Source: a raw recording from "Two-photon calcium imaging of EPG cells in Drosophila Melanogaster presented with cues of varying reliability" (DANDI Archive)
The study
The authors image EPG neurons, the head-direction (compass) cells of the Drosophila central complex, while flies get visual and/or wind cues of varying reliability. They ask how cue reliability shapes the head-direction signal and how cues are combined and learned.

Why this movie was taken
It is one of many recordings in the collection, not chosen for what it shows. A head-fixed adult female (fly 62, 60D05/GCaMP7f) walks on a ball while a bright stripe rotates around her in open loop, regardless of her turns; its speed, direction and position are not in the file. GCaMP7f brightens with calcium, a proxy for activity. The protocerebral bridge runs across the frame; each half maps the full circle of directions. Top: fluorescence, mean of 12 planes. Bottom: rise above each pixel's 20th percentile in this clip, more smoothed; leftover brain movement also shows there. Frames run from 0 to 29.88 s (138, about 0.22 s apart), each averaging two volumes. Rigid in-plane motion correction was large (up to 8.9 raw pixels); depth is lost; no scale; the picture may be rotated or mirrored. Ball heading, logged every 1 s to 27 s, totals -836 degrees, with brief pauses (e.g. 2-4 s).

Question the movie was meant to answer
How does activity across the bridge behave over time while the stripe rotates independently of the fly's turns, and does it relate to her turning?

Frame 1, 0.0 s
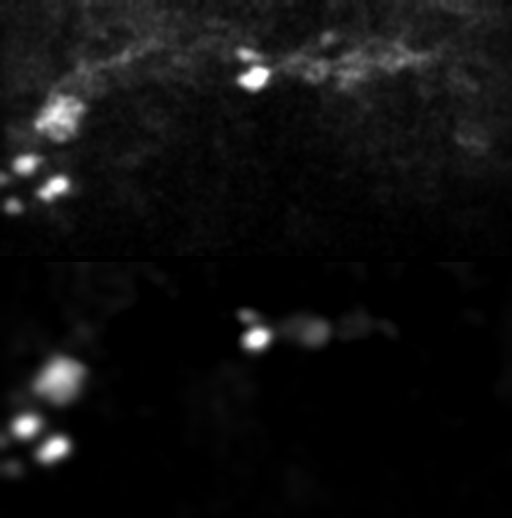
The protocerebral bridge holds the axon terminals of the EPG neurons, the fly's compass cells. Each EPG neuron has its dendrites in one wedge of the ellipsoid body, a ring outside this view, and sends an axon to one glomerulus on one side of the bridge. From other work, local excitation and broad inhibition confine activity to a single bump on the ring, which appears as one bump in each half of the bridge. Self-motion signals shift the bump as the fly turns, while visual inputs tie it to landmarks. Here the stripe ignores her turns, so the two sources should conflict, and the bump could follow either or compromise.

At this moment, GCaMP7f reports strong calcium in the textured glomerular region at the lateral end of one half, and a weaker rise near the midline in the other half. That pairing fits two copies of one heading, because both halves run through the directions in the same order across the brain. The arbor between them is dim, as expected under inhibition. The smooth, compact spots beside the lateral end and at the midline are probably cell bodies or neurites, so I would not read them as bump position. One frame cannot show which cue leads.

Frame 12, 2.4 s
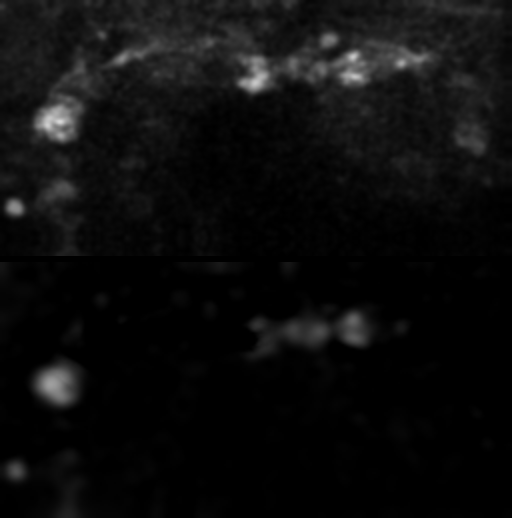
The compass bump weakens in place, with only a brief sign of a move. In the half that was weaker at first, EPG terminals beside the midline stay active, while calcium flickers in the next glomerulus outward from about 1.5 s and just exceeds them by 2.4 s. Its partner at the opposite lateral end holds until about 1.5 s, then loses more than half its rise by 2.4 s, and its inward neighbours gain nothing, so matched movement of the two copies is not established.

The midline patch drops sharply between 1.5 and 2.0 s and now looks textured, so it may include terminals, contrary to my earlier reading. Its loss would fit a bump fading or moving off it, but a compact spot beside the lateral end vanished within the first 0.2 s and the tissue starts to shift at 2.4 s, so depth movement probably contributes.

The flicker and fade begin as her turning dies away, 39 degrees in the first second and 8 in the next. EPG bump amplitude rises with rotational speed in other work (PMC9729112), which could explain the weakening; the stripe could also contribute.

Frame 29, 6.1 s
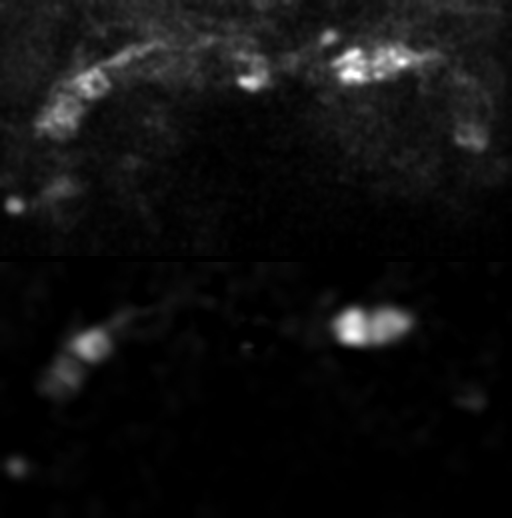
The compass bump backs across the ring's wrap-around while the fly stands still, then returns and steps forward along the bridge in both halves. From 2.6 to 4.1 s calcium falls almost to baseline at the lateral end of one half and much of the way beside the midline in the other, while the far lateral end rises with a faint gain just outside the midline patch. The brain also shifts during this pause by about a sixth of a glomerulus, but the exchange survives removal of that shift, so the slide is probably neural although weak. With no net turn logged from 2 to 4 s, turning cannot easily explain it; the stripe or drift could.

From 4.4 s, as she starts turning again, the lateral end recovers together with the second glomerulus outward in the other half, counting the near-midline one as first. Between 5.5 and 6.1 s the lateral end falls as its inward neighbour rises, the third glomerulus outward is recruited, and the far lateral end fades. Both copies shift the same way across the brain, as expected for one change in represented heading.

The signal grows about threefold from the pause to 6.1 s, as EPG amplitude does with rotational speed (PMC9729112). The step follows the pause, so turning could drive it, but so could the unlogged stripe.

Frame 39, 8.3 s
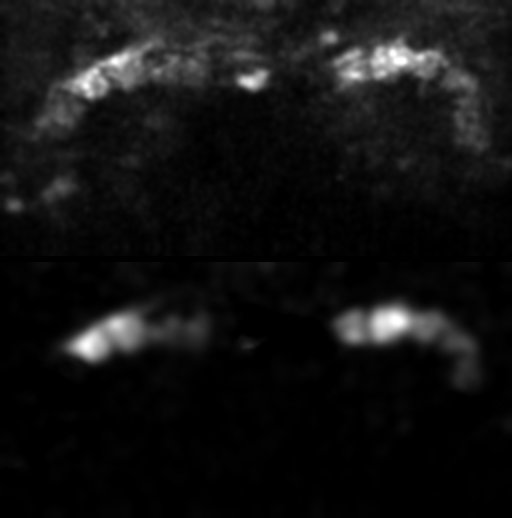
The compass bump holds, slips back, then advances faster. The glomeruli recruited at 6.1 s keep their activity until about 6.8 s. At 7.2-7.6 s calcium returns to the lateral end of one half and to the far lateral end of the other, the pairing expected if the bump backs up across the ring's wrap-around, so the earlier step was partly undone.

From 7.9 to 8.3 s both copies move forward together. In one half the lateral end goes quiet and activity spreads inward; in the other the peak passes from the second glomerulus outward from the midline to the third. Weaker calcium now extends ahead of both peaks. Slow GCaMP decay would leave a tail behind, so the bump has probably broadened, as might happen if a displaced input recruits new EPG neurons before inhibition silences the old ones. Movement within the averaging window could also contribute.

The ball keeps turning one way throughout, 66, 53 and then 80 degrees in successive seconds, so the slip back has no matching reversal at that resolution. Competition with the stripe could cause it, though brief counter-turns within a second remain possible.

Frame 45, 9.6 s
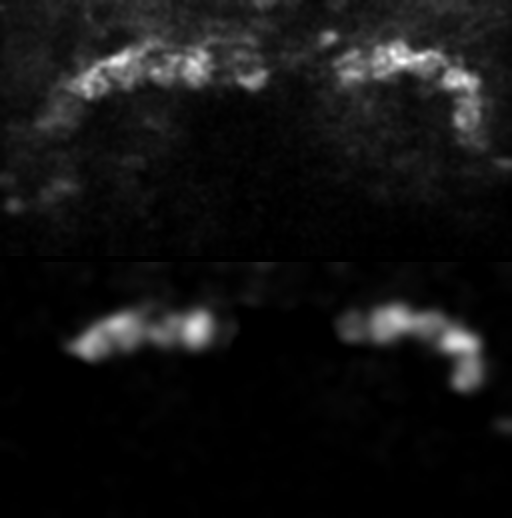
The compass seems to be igniting a new bump ahead of the old one rather than sliding smoothly. From 8.5 to 8.9 s the old peaks hold in both halves. From about 8.9 s, calcium climbs roughly two glomeruli ahead of each: in the inner part of one half, and in the outer glomeruli of the other. By 9.6 s the new site is the strongest in the first half and level with the old peak in the second, while the glomerulus between stays dimmer and the trailing ones weaken, most clearly the second outward from the midline. The midline patch and the far lateral end stay quiet, so the new bump remains short of the wrap-around. The weak leading signal I called broadening at 8.3 s was probably the start of this second peak.

In ring-attractor models, a strong input displaced by about 90 degrees or more makes a bump emerge at the new place before the old one disappears, while smaller displacements slide it (PMC9286743). The steady old peaks until about 9.2 s argue against mere indicator decay. She turned fast until about 9 s and then stopped, so turning, the stripe, or a weakly labelled glomerulus making a slide look like a jump all remain possible.

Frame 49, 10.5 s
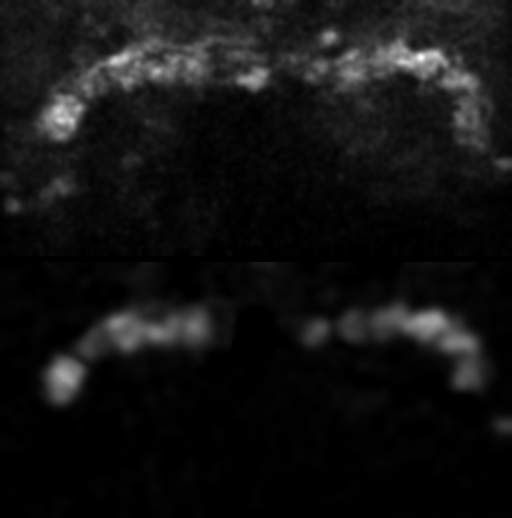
The compass has not settled on the leading site that I thought was taking over. That site stays strongest in the inner part of one half until 10.0 s, then loses calcium by 10.5 s as the lateral end of the same half goes from dark to rival the half's strongest. A smaller rise appears beside the midline in the other half while the outer glomeruli fade. This is the pairing of the two heading copies seen at the start, and nearby compact spots hardly change, so EPG activity explains it better than brain motion.

The returning heading lies more than a quarter of the ring from the fading one. The terminals that a forward slide would cross, at the midline patch and the far lateral end, stay dark, and those on the backward side are weakening. The old heading therefore seems to ignite again instead of being reached by a slide. Activity persists mid-half on both sides, so heading is poorly defined, probably with inhibition not yet selecting one bump, though lingering GCaMP signal would add to the spread.

The ball logs almost no net turn from 9 to 11 s, so her turning is an unlikely trigger; the stripe or the network's own dynamics fit better.

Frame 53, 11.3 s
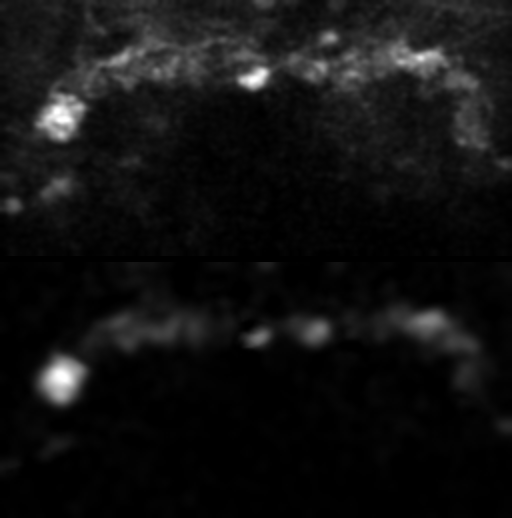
The compass is now consolidating onto one heading: the poorly defined state at 10.5 s is giving way to a bump at the lateral end of one half, paired with the glomerulus beside the midline in the other. Calcium at that lateral end rises by 10.7 s, holds, then climbs again by 11.3 s, while the rest of its half fades, inner end first and the middle mostly after 11.1 s. This growth with loss elsewhere is what shared inhibition would produce when one group of EPG neurons wins, though the slow GCaMP decay may make the losers seem to linger.

The other half is less settled. Its near-midline terminals strengthen and its outer glomeruli dim, yet a mid-half glomerulus stays about as active as the new site.

The midline patch and the spots beside the lateral end brighten slowly too, while a steady spot elsewhere near the bridge does not change, so depth movement is unlikely. They may be cell bodies or neurites of the winning neurons, with slower calcium. She barely turns until 11 s, so the win begins without a turn to drive it.

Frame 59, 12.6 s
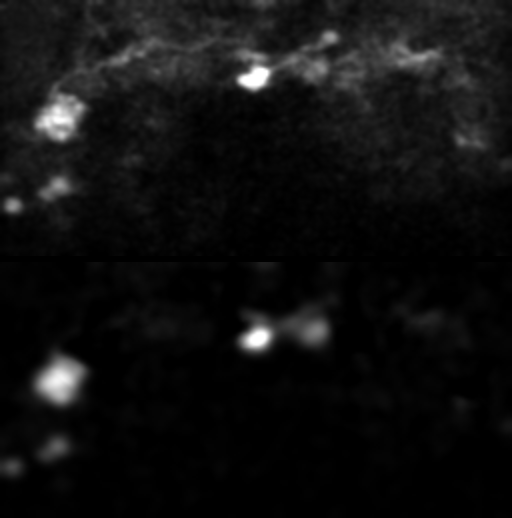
The compass completes the consolidation I described at 11.3 s, but only after its competitor makes one last return. Around 11.8 s, EPG terminals in the middle of both halves regain calcium while the lateral end of one half and its partner beside the midline dip, a matched swing that suggests two headings still competing. From 12.0 s the lateral-midline pair recovers and the mid-half activity collapses, nearly gone by 12.6 s. The winner holds without moving while the rest falls silent, as expected if shared inhibition selects one bump; the fade over about half a second probably includes GCaMP decay.

The midline patch, the spots beside the lateral end and thin neurites also stand out more, much as the spots did with this same heading at the start. The spots climb about a second behind the lateral end while the rest of the tissue stays steady, so they probably belong to the winning EPG neurons, with cell bodies accumulating calcium more slowly than terminals. She is turning again by now, about 57 degrees between 11 and 12 s, yet the winning heading stays put.

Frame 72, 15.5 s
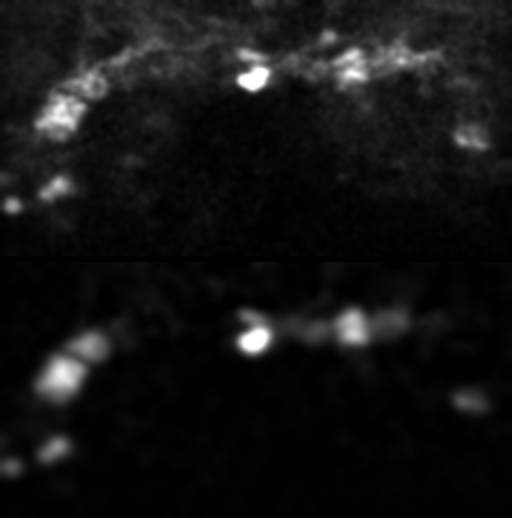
The compass holds its winning heading, tests a small forward step, slips backward while weakening, then jumps forward. The paired copies stay put until about 13.3 s. At 13.5-14.0 s the second glomerulus outward from the midline brightens together with the opposite lateral end and, faintly, its inward neighbour, a brief matched step that is gone by 14.4 s.

From 14.0 to 15.0 s calcium falls in both copies as the far lateral end rises, probably the bump backing across the ring's wrap-around, as at 7.2-7.6 s. Then, within half a second, EPG terminals two and three glomeruli outward from the midline brighten, and the opposite lateral end recovers with its inward neighbour. This matched change points to a forward shift in represented heading. The far lateral end remains active, so the old heading, or its calcium signal, lingers.

The spots and midline patch stay bright while the terminals dim and recover, as slow calcium in cell bodies or neurites would. She turns slowly until 15 s and faster after it, so a resumed turn or the stripe could drive the jump.

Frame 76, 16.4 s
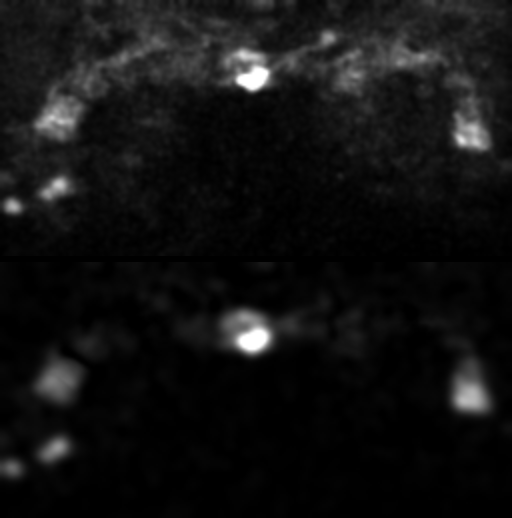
The compass reverses again: the forward jump at 15.5 s lasts only until about 15.7 s, and the bump then backs across the ring's wrap-around. In one half, the inward neighbour of the lateral end fades first, the lateral end weakens by 16.4 s, and the innermost terminals beside the midline patch strengthen. In the other, the second and third glomeruli outward from the midline fall nearly silent while the far lateral end brightens from 15.9 s and recruits its inward neighbour. The far-lateral activity I called lingering at 15.5 s was therefore a live competitor.

The spots beside the lateral end hardly change, which argues against brain motion. In the midline patch the upper terminals brighten with this heading; its compact part is too bright here for its changes to be judged.

The shift is probably about a third of a turn in 0.7 s, far faster than the 40-60 degrees per second logged on the ball around this time. A pull from the stripe or a brief fast turn could explain it. The glomerulus beside the midline in the second half stays faint, so slide and jump remain hard to separate.

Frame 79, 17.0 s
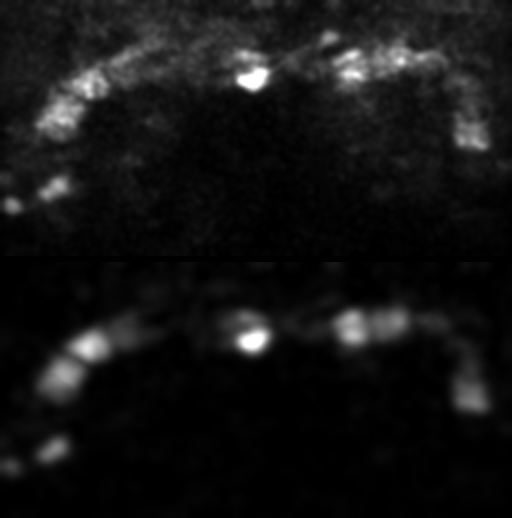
The compass swings forward again, so the backward move at 16.4 s was an excursion rather than a new stable heading. From 16.6 s, EPG terminals inward of the lateral end in one half and those two and three glomeruli outward from the midline in the other gain calcium together, and keep climbing to 17.0 s. The lateral end itself brightens until 16.8 s, then yields to its inward neighbour, so the returning bump lies slightly further forward than at 15.5 s. The far lateral end and the terminals of the midline patch fade only partly and stay active, which fits inhibition of the losing heading plus slow GCaMP decay, or a rival that is not yet beaten.

The steady spots beside the lateral end argue against brain motion.

These swings recur roughly every 1.3 s, perhaps because turning and stripe signals pull the bump apart. Rapid left-right turns could do the same, and heading logged once per second cannot exclude them.

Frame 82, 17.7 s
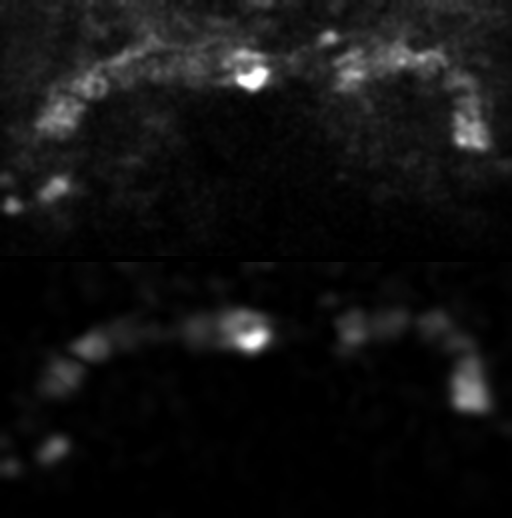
The compass is giving up the heading it reached at 17.0 s, and a third handover within about two seconds is under way. The EPG terminals two and three glomeruli outward from the midline hold until 17.2 s, then lose calcium quickly by 17.4 s and fade further. In the opposite half, the lateral end dims first and its inward neighbour follows. Over the same period the far lateral end strengthens and recruits glomeruli inward of it, while its partner terminals at the midline patch, and faintly those beside it, gain calcium. The spots beside the lateral end stay steady, so this matched change is neural.

The fading lateral end lies between the two headings on the wrapped map, yet it never brightens as activity shifts. That fits one group of EPG neurons declining while another ignites better than a bump sliding backward, although a fast slide could be blurred by averaging and GCaMP decay. Both copies remain weak and spread, so inhibition has probably not yet selected a winner. The return near 1.3 s supports alternation between two headings.

The ball logs no net turn between 17 and 18 s, so a sustained turn does not drive this handover; the stripe or competition within the network could.

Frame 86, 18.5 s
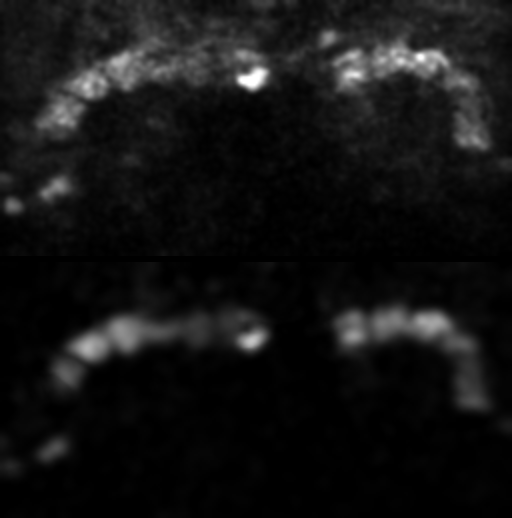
The compass swings forward once more, so the backward heading it was turning to at 17.7 s never won outright. That heading holds only weakly until 18.1 s, with activity mainly at the far lateral end of one half and the midline patch of the other. By 18.3 s both sites are losing calcium. EPG terminals inward of the opposite lateral end begin to rise together with the second to fourth glomeruli outward from the midline in the other half, then climb steeply by 18.5 s; the near-midline glomerulus itself stays silent.

The matched change, with slowly fading spots beside the lateral end, points to neural activity. The new glomeruli brighten almost together, favouring ignition of a displaced group over a stepwise slide, though a fast slide would be blurred. Each copy spans two or three glomeruli, so the bump is broad, and the old sites linger, partly through GCaMP decay.

The return comes about 1.5 s after the last and extends the alternation, but it lands about one glomerulus further forward than at 17.0 s, so the forward rival advances with each swing. Turning and stripe remain inseparable as causes.

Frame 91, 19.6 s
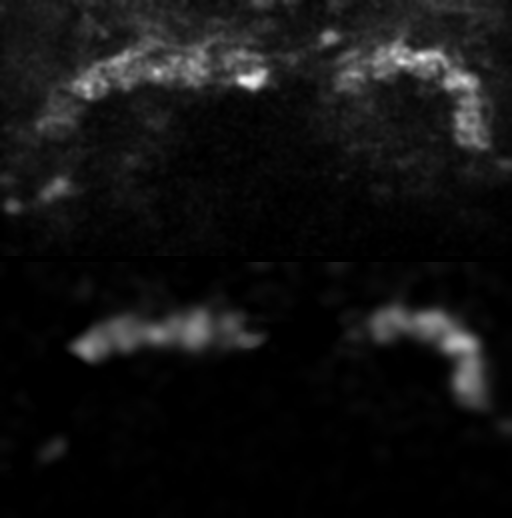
The compass moves on forward instead of falling back, so the alternation I described between two headings breaks here. Up to 18.8 s the broad bump holds. Then its trailing edge goes quiet: EPG terminals at the lateral end of one half lose calcium by 19.0 s, and those of the second glomerulus outward from the midline in the other fade through 19.6 s. The leading side gains at the same time, with terminals in the inner part of the first half and in the outer glomeruli of the second climbing steadily, until the fifth glomerulus outward is the strongest there.

The midline patch fades while the far lateral end keeps a steady, weaker activity left from the backward rival. The two rivals now close on the same territory from opposite sides, so the filling in could be a forward slide or a merging of both. In the first half, old and new peaks flank weaker terminals, as in the handover at 9.6 s. Each copy now spans about four glomeruli, partly through GCaMP decay, so heading is poorly defined. Turning, about 46 degrees between 18 and 19 s, or stripe motion could drive this.

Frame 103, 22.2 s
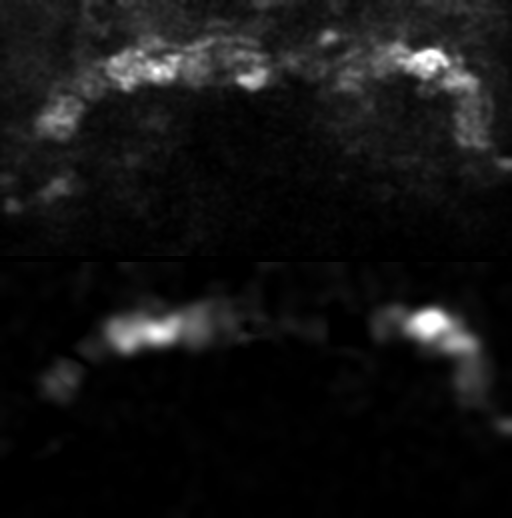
The compass gathers its spread activity on one intermediate heading, then edges backward, so the forward slide I inferred at 19.6 s did not continue to the far lateral end. Through 20.5 s activity stays spread, and the outer glomeruli of one half even flare together with the inward neighbour of the other half's lateral end. From 20.9 to 21.8 s the middle EPG terminals gain calcium in both halves while that neighbour fades. Between 21.8 and 22.2 s the leading edge drops steeply in both halves, while terminals just behind the peak gain, so each copy narrows and shifts backward by up to one glomerulus. Growth of one group with loss around it fits local excitation and shared inhibition merging spread activity into one bump, now on the move.

The outermost lateral glomerulus also brightens by 22.2 s, with only a trace of a partner beside the opposite midline. The surrounding tissue is steady, so brain movement is unlikely, but I would not yet call it a second heading. The stripe and turning remain inseparable as causes.

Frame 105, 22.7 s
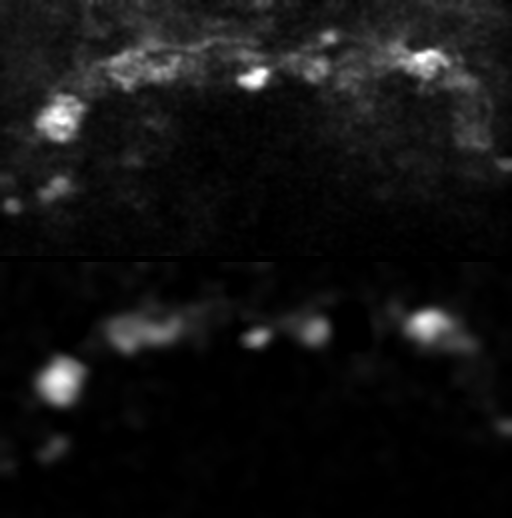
The compass is igniting a second heading rather than settling on the intermediate one I described at 22.2 s. By 22.5 s calcium has climbed steeply in EPG terminals at the lateral end of one half, and a weaker rise appears beside the midline in the other. This is the missing partner, so the lateral brightening at 22.2 s probably was the start of a real heading signal.

The mid-half bump loses its leading edge first, then dims in both halves, more in the half with the bright lateral end. The territory between old and new sites stays dim, which favours a displaced group igniting and suppressing the old bump through shared inhibition over a backward slide, though both headings still coexist and GCaMP decay prolongs the loser. The gap is more than a quarter of the ring, the range in which models jump instead of slide (PMC9286743).

The midline patch and the spots beside the lateral end begin to brighten too, as with this heading around 12 s, while other tissue is steady, so they probably belong to these neurons. The ball logs only 14 degrees between 22 and 23 s, so her turning is an unlikely trigger for so large a jump.

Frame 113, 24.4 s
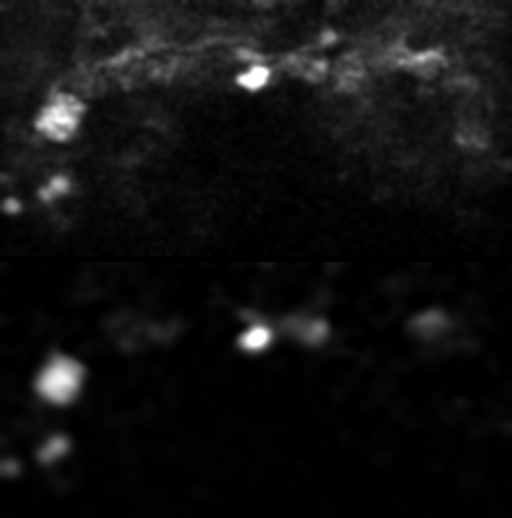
The compass finishes the handover that began at 22.7 s: the lateral-midline heading wins, and the mid-half bump dies away in both halves. EPG terminals at the lateral end stay strongly active, while the mid-half terminals lose calcium gradually, leaving only a weak remnant on each side by 24.4 s. That takes about 1.5 s, longer than the collapse around 12 s, so the losing neurons probably kept firing for a while under growing inhibition, beyond what GCaMP decay explains. The second glomerulus outward from the midline flickers without a sustained matching step, so the new heading holds still. Its near-midline copy stays weak and gains little.

The spots beside the lateral end and the midline patch keep brightening after the lateral terminals plateau. They probably include cell bodies or neurites of the winning neurons, where slower calcium build-up and clearance would explain this and their persistence around 15 s; depth movement is unlikely because other tissue stays steady. The far lateral end stays dim, so the midline rise need not signal a backward shift. What drove the win remains unresolved.

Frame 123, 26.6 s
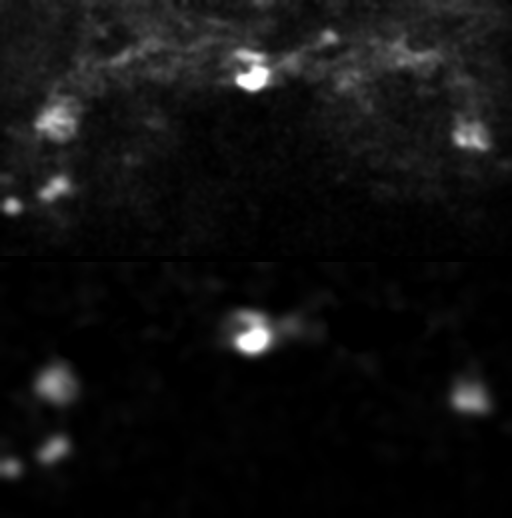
The compass first sharpens around the winning heading, then begins a backward step across the ring's wrap-around. The mid-half remnants fade, nearly gone by 24.9 s in one half and more slowly in the other, while the active lateral end holds, slightly weaker, until about 26.2 s. The far lateral end of the opposite half starts to gain calcium at 25.5 s, then climbs sharply by 26.6 s as the first lateral end drops and its partner beside the midline fades.

The textured upper part of the midline patch brightens with the far lateral end, as its heading partner should. The midline rise I discounted at 24.4 s may therefore have been an early part of this shift. Steady spots beside the lateral end argue against brain motion.

Old and new sites are ring neighbours and the middle stays silent, so this looks like a narrow bump sliding, unlike the jump at 22.7 s. Slow stripe motion or a turn could drive it.

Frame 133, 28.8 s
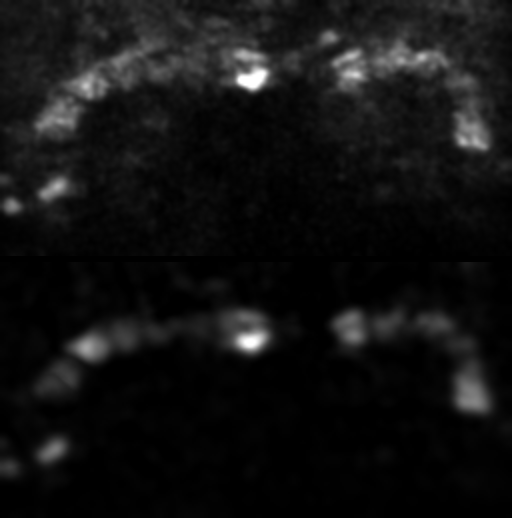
The compass completes its backward slide by 27.0 s, then loses its narrow bump, as a second, forward heading grows while the backward one persists. At 27.0 s the far lateral end dominates and the opposite lateral end is nearly dark, but that lateral end partly rebounds by 27.3 s. From then on, its inward neighbour and the second glomerulus outward from the midline in the other half gain calcium, slowly until 28.4 s and then sharply by 28.8 s. This matched forward change resembles the heading around 17.0 s.

The far lateral end and the midline patch lose only about a third of their signal over nearly two seconds, so continued firing is likelier than GCaMP decay alone. Weaker activity also fills much of both halves, including the outer glomeruli of the second, leaving heading poorly defined. Inhibition has probably not yet selected one bump, though a general rise in EPG excitability with walking could contribute.

The spots beside the lateral end dim slightly, consistent with slow calcium clearance in the earlier winners. Turning after 27 s is not logged, so the cause stays open.

